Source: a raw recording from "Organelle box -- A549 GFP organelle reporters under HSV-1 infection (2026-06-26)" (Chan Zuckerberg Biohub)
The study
Live A549 human lung adenocarcinoma cells, each well carrying one GFP-tagged organelle marker, are left uninfected or given mCherry-tagged herpes simplex virus 1 (HSV-1) at MOI 3 and imaged on a spinning-disk confocal.

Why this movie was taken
It is one of 32 infected fields (wells B1, C1) for the NPM1 marker, with 9 uninfected fields (well A1) as control; the collection surveys organelle markers during infection, and this field was not chosen for what it shows. Four panels of one field: top left, GFP-tagged NPM1 (nucleolus marker), a maximum projection that may not span the cells' whole depth; top right, label-free phase, one plane; bottom left, the virus's mCherry, which fills infected cells, one plane; bottom right, Hoechst (DNA), one plane. Seven frames, at 0, 3, 6, 9, 12, 15 and 18 h after virus was added; 0.352 µm per pixel. Cells can move, divide or detach unseen between frames. Fluorescence is reduced in size, with fixed contrast and gamma 0.7, and the brightest parts can saturate. There is no correction for bleaching, drift or focus. Fields of one well may overlap.

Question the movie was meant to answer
Do the NPM1 signal, DNA staining, cell shape and viral mCherry change over 18 h after HSV-1 is added, and if so when and in which cells?

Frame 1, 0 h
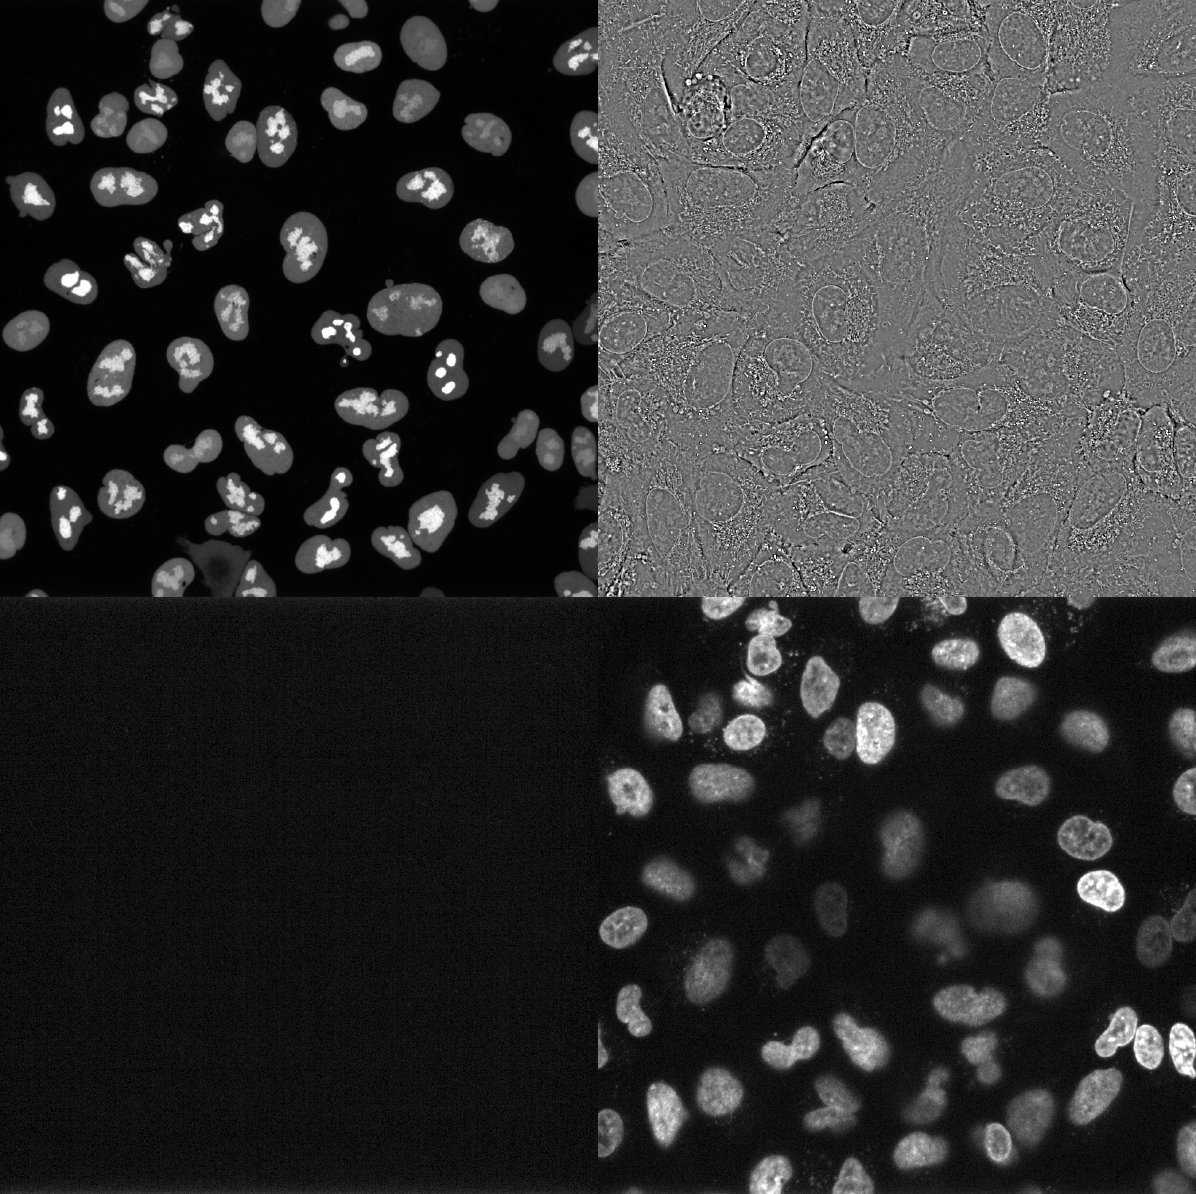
These A549 cells have just met the virus, and they still look like an uninfected, metabolically active epithelial sheet. NPM1 is an abundant protein of the nucleolus's outer granular component, where it helps assemble ribosomal subunits, and it exchanges constantly with the nucleoplasm. Accordingly, GFP-NPM1 fills bright, irregular, multilobed nucleoli over a weaker nucleoplasmic pool, a form consistent with active ribosome production. Some nuclei instead hold compact, rounded nucleoli, and others show little nucleolar enrichment, so the cells vary before any viral effect. One flat cell body near the lower edge carries faint NPM1 throughout but shows no nucleus of its own: Hoechst there is only fine puncta, and its dark centre is granular cytoplasm. It is probably an anucleate fragment, perhaps left by a faulty division.

Hoechst shows DNA spread through intact nuclei, several of them lobed or budded; brightness differences partly reflect focus in this single plane. Phase shows a mostly flat, spread layer with granular cytoplasm, plus a few rounder, more refractile cells.

Viral mCherry is undetectable, as expected before viral gene expression. In other work, HSV-1 delivers its genome to the nucleus, builds replication compartments there, pushes host chromatin to the margin [PMC5378911] and disperses or remodels nucleolar proteins, NPM1 included [PMC3019417]. The experiment asks whether NPM1, DNA and cell shape follow that course, and whether mCherry-positive cells change first.

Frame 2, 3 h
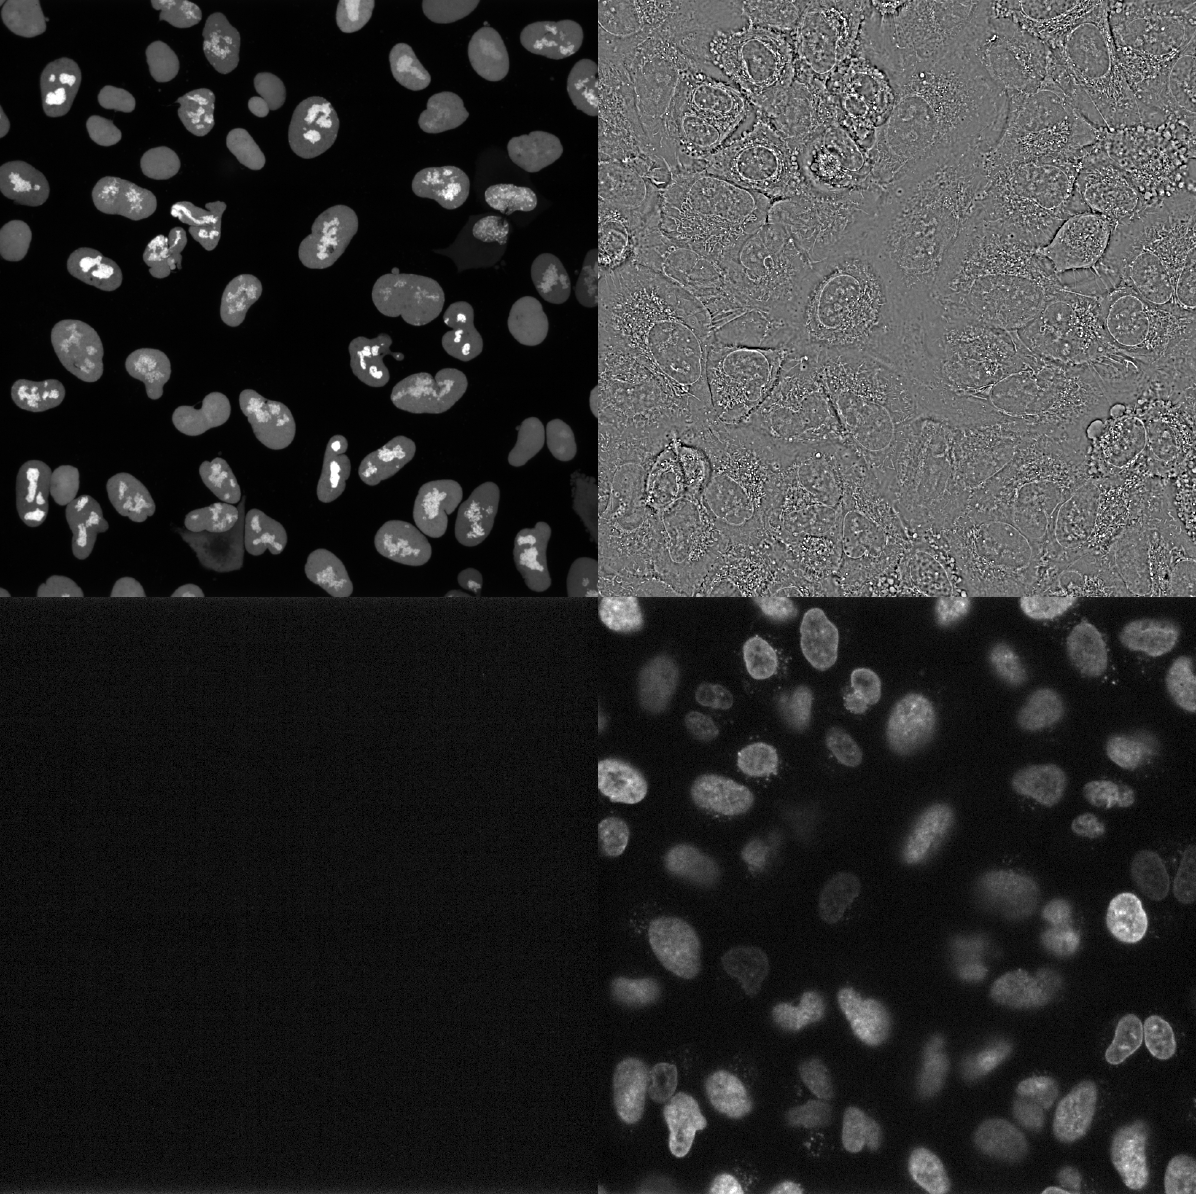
The nucleoli are beginning to loosen in part of the population. Several nuclei that can be followed keep their NPM1 domain, but it becomes dimmer, lacier or more broken up, while others keep dense, bright nucleoli. Across the field, NPM1's typical enrichment over the nucleoplasm falls from about 4-fold to 3-fold, and nuclei without clear enrichment rise from about 8% to 25%. Two other infected fields shift the same way. Uninfected fields lose some contrast too, once substantially, but at most 8% of their nuclei lack enrichment. NPM1 may therefore be leaving the granular component partly as an early response to infection, before the reporter is detectable.

Two adjacent small nuclei toward the upper right contain many fine NPM1 specks within faintly labelled cytoplasm. They are probably daughters of an unseen division: NPM1 disperses at mitosis and returns through small prenucleolar bodies. The lower NPM1-filled cell body looks unchanged and still shows no Hoechst nucleus, so it cannot be gathering NPM1 back as the daughters do.

Some cells are now more refractile, vacuolated or blebbed, as a few uninfected cells also are, but most remain spread. Hoechst shows no clear chromatin margination.

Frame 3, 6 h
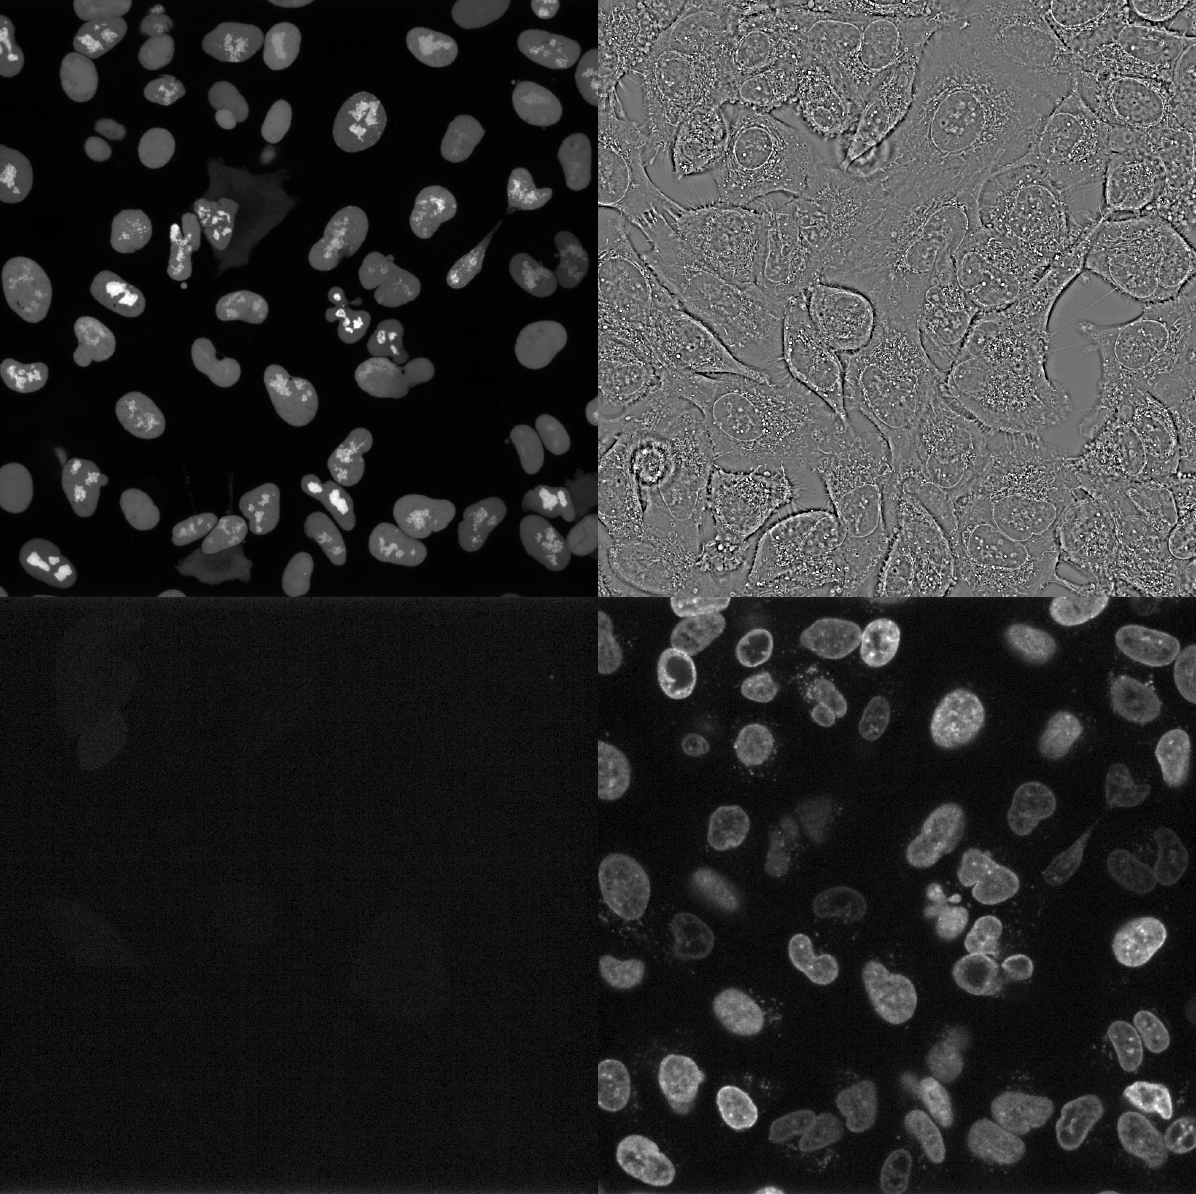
The virus has now begun expressing its genes in a first few cells: very faint mCherry fills cells toward the upper left, at the left and right of centre. At least three of these contain nuclei whose Hoechst is hollowed out and rimmed at the edge, probably because growing viral replication compartments displace host chromatin. Their NPM1 is diffuse or only weakly clustered; the left cell's nucleus, probably the budded one seen at 3 h, has a weaker nucleolus than before, consistent with granular-component dispersal. Diffuse NPM1 alone is not diagnostic, since some nuclei had it at 0 h, and many mCherry-negative cells keep compact nucleoli.

The presumed daughters support the earlier division reading: their NPM1 has left the cytoplasm and gathered into larger foci, and a thin nuclear strand, probably a chromatin bridge, joins them as they separate. Left of centre, a lobed nucleus now has NPM1 in the cytoplasm beside it, possibly through a ruptured envelope.

Cells have retracted, opening the first small gaps in the sheet, including where mCherry is undetectable. Uninfected fields instead close their gaps over these hours, so retraction is probably an early effect of infection or inoculation, running ahead of the reporter in some cells.

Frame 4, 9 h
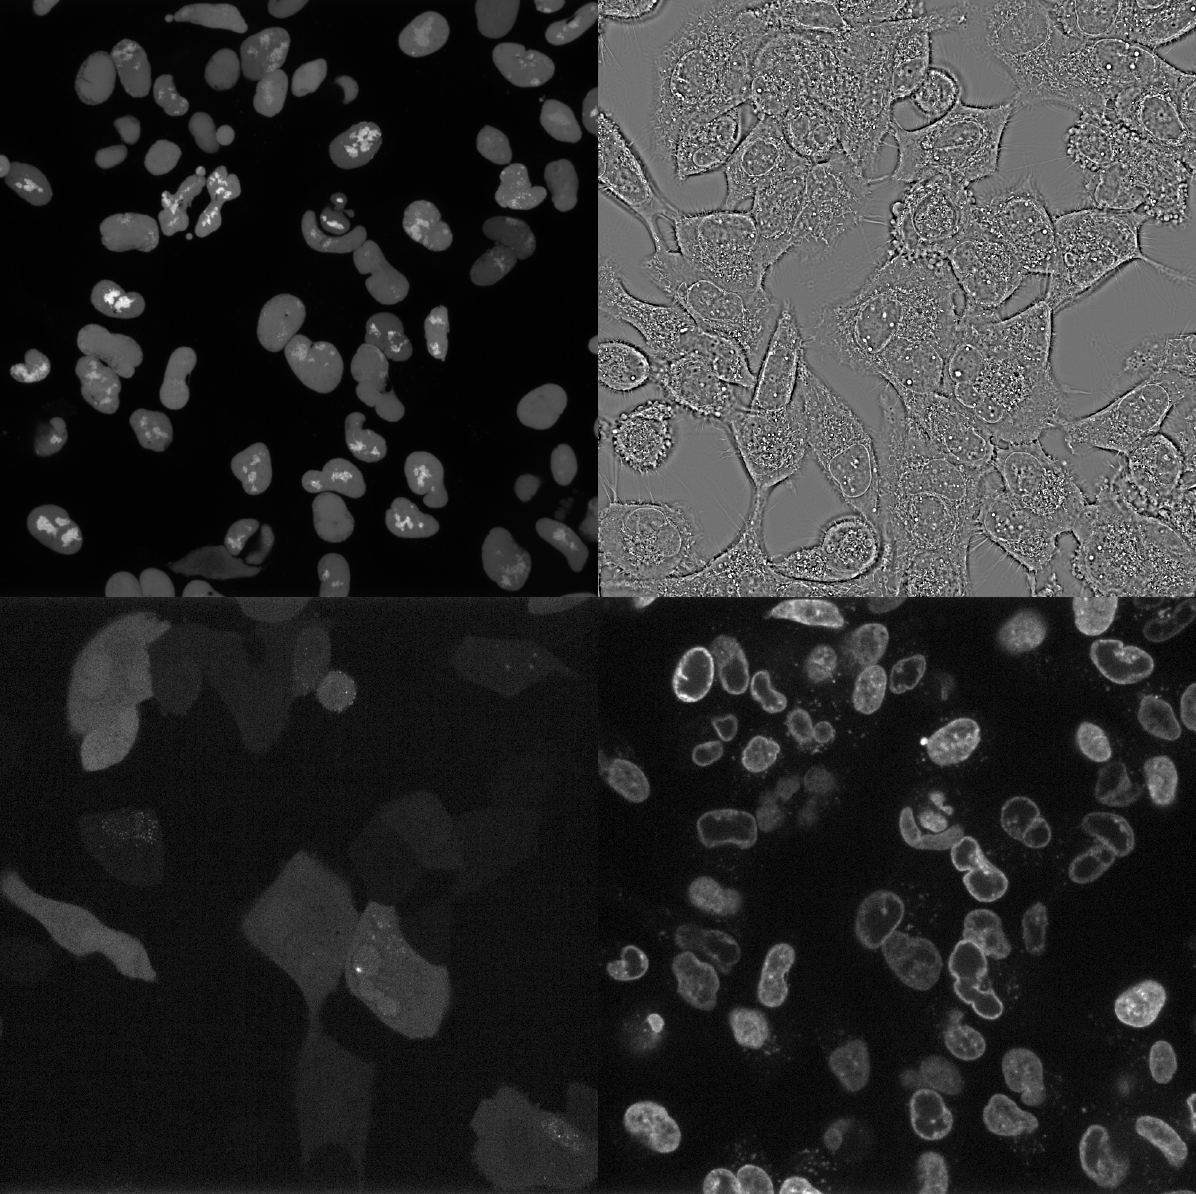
Infection is now in a productive-looking phase and recruiting more cells: viral mCherry has risen strongly in the cells that were first faintly positive, and about twenty cells now carry it at differing levels, many very dim, so onset is staggered. Chromatin changes track it. Nuclei in the upper-left, left and central positive cells have hollow Hoechst interiors with bright rims, and some dimmer positives show this too, consistent with expanding replication compartments pressing host DNA outward. NPM1 is largely diffuse in most of these nuclei, although some keep clusters, so its dispersal is less uniform.

Several mCherry-negative nuclei keep dense nucleoli and evenly textured DNA, while a few combine diffuse NPM1 with unmarginated chromatin. Rimmed DNA, in nearly half of nuclei here but few uninfected ones, is therefore the better sign of infection.

Gaps have widened to about a tenth of the field, around both positive and negative cells. A blebbed, mCherry-negative cell at the left has rounded up; part of its DNA looks compact and bright in this plane, but it keeps an NPM1 nucleolus, so stress or rounding is as likely as death.

The cytoplasmic NPM1 left of centre is gone. A ruptured envelope can reseal [PMC8657813], and a lobed nucleus in an uninfected field likewise recovers; an overlapping cell could also explain it.

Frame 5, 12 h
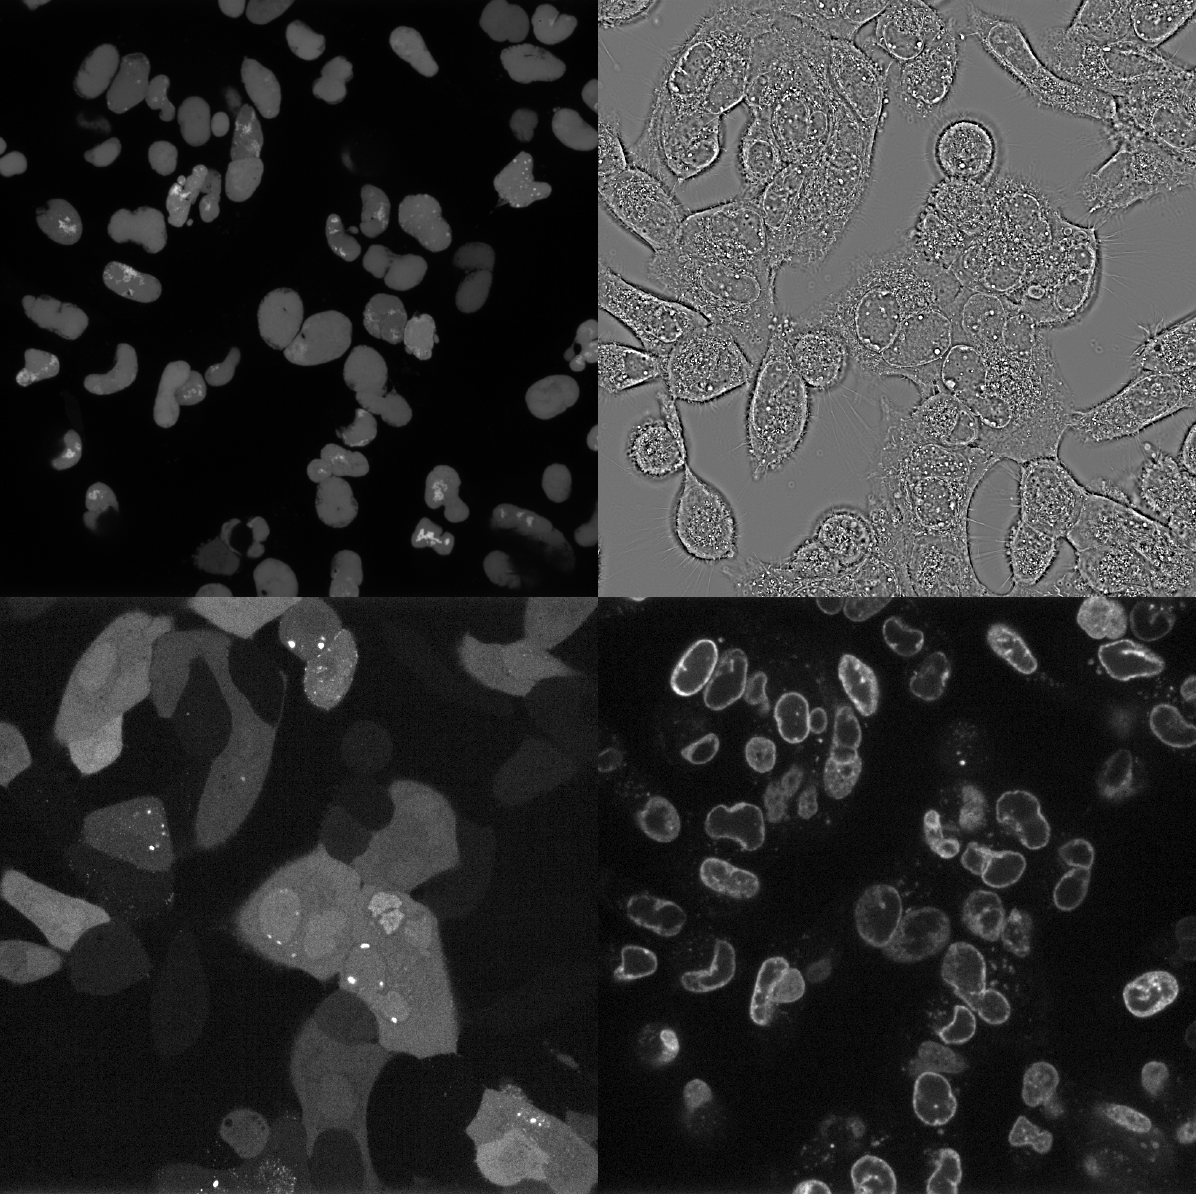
Infection has now reached most of the field, and the nucleolus is losing its NPM1 store in many more cells. mCherry has brightened further in the earlier positives and appeared in new cells at levels from strong to barely detectable, so onset remains staggered; late starters and spread from neighbours could both contribute.

GFP-NPM1 now fills most nuclei almost evenly: about 70% lack clear nucleolar enrichment, against few uninfected nuclei. The viral protein UL24 can disperse NPM1 by itself [PMC3019417] and is a candidate cause. In one left-side nucleus that can probably be followed, the bright nucleolus shrinks while evenly textured chromatin becomes rimmed and clumped, although mCherry there is still very weak. Nuclear remodelling can therefore precede strong reporter signal.

At the upper left, dim territory of slightly unequal mCherry at 9 h is now one arch of even mCherry reaching across several nuclei, an early candidate for fusion.

Some positive cells carry bright mCherry puncta, possibly aggregates or lysosomal accumulations. Right of centre, mCherry concentrates in lobed patches over a nucleus, perhaps replication compartments.

Gaps widen to about 16% of the field as cells retract into rounded or teardrop shapes, consistent with weakening adhesion. Uninfected sheets close up over this time, so the retraction belongs to the infected wells even where mCherry is weak.

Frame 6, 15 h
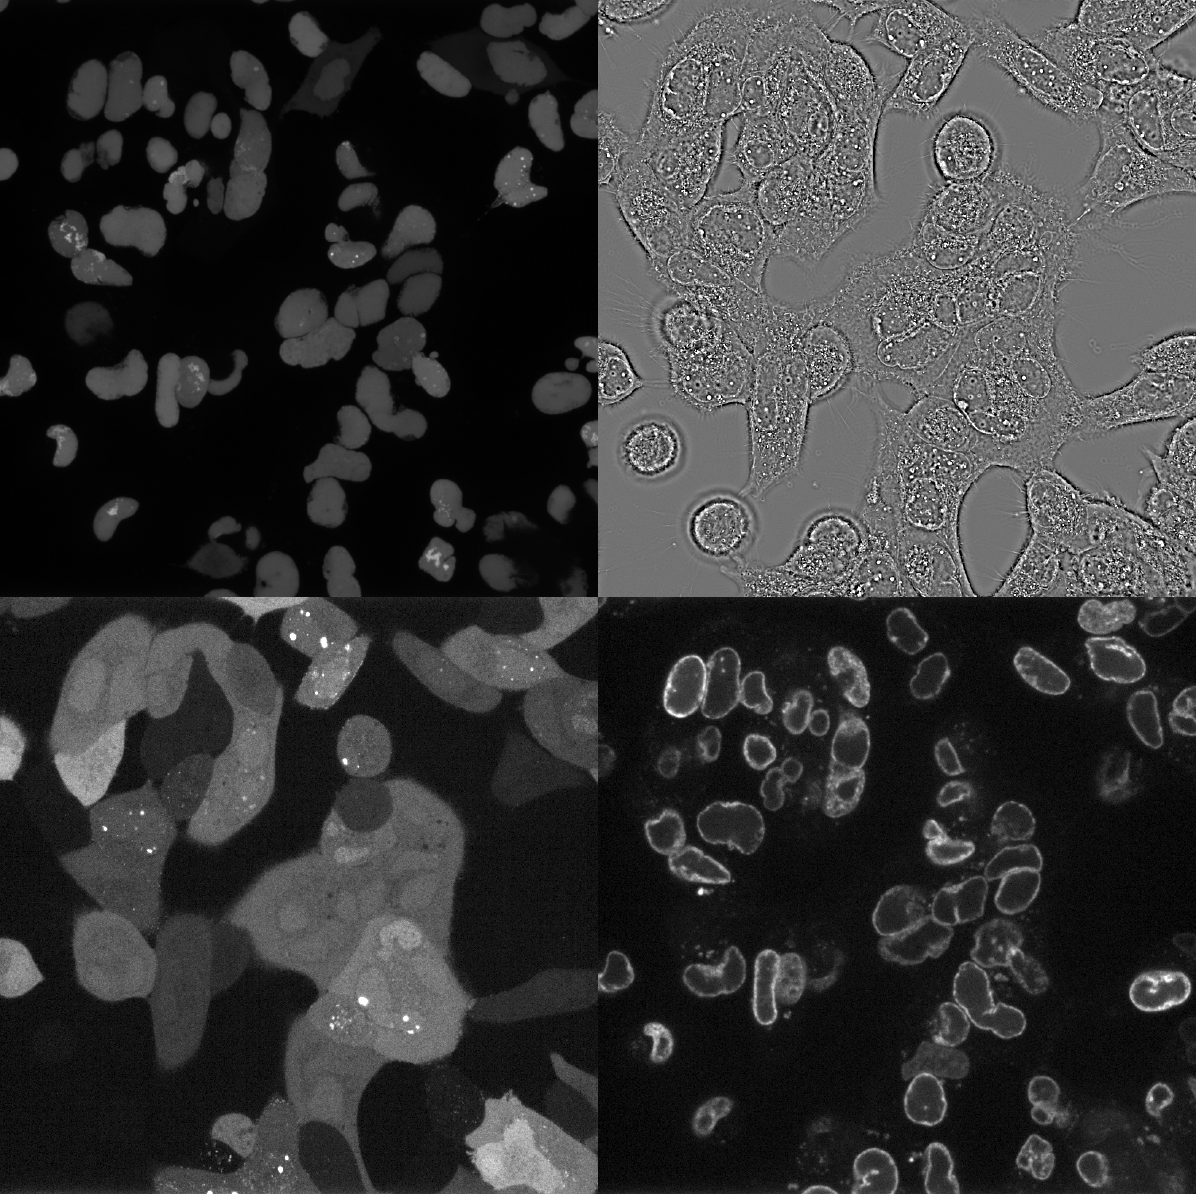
Infected cells at the centre now appear to be fusing. Neighbours with distinct mCherry levels at 12 h have become one broad area of nearly uniform mCherry around several nuclei, and phase shows no clear borders between them. The brighter partner fell by about a fifth while the dimmer one rose to meet it, as expected if cytoplasm mixed; most infected cells only brightened. Viral glycoproteins on infected cell surfaces can join membranes. Overlap or changed cell height remain possible. A brighter cell still has a sharp edge against this area, so not all neighbours have merged.

Infection also advances elsewhere: mCherry rises in late starters at the left and in the round cell above the centre. More nuclei have hollow, rimmed Hoechst, and NPM1 is diffuse in most.

Near the top, an mCherry-positive, puncta-bearing cell now has NPM1 throughout its spindle-shaped cytoplasm, though its nucleus stays somewhat brighter and its Hoechst rim persists. An angular cell at the upper right shows a weaker version. Both suggest leakage or altered transport across the nuclear envelope.

Of two round cells at the lower left, one was already round and the other has rounded from a teardrop. Both keep NPM1 clusters and now have rimmed, hollow DNA while mCherry is barely detectable, so they are probably infected and rounding can precede clear reporter signal.

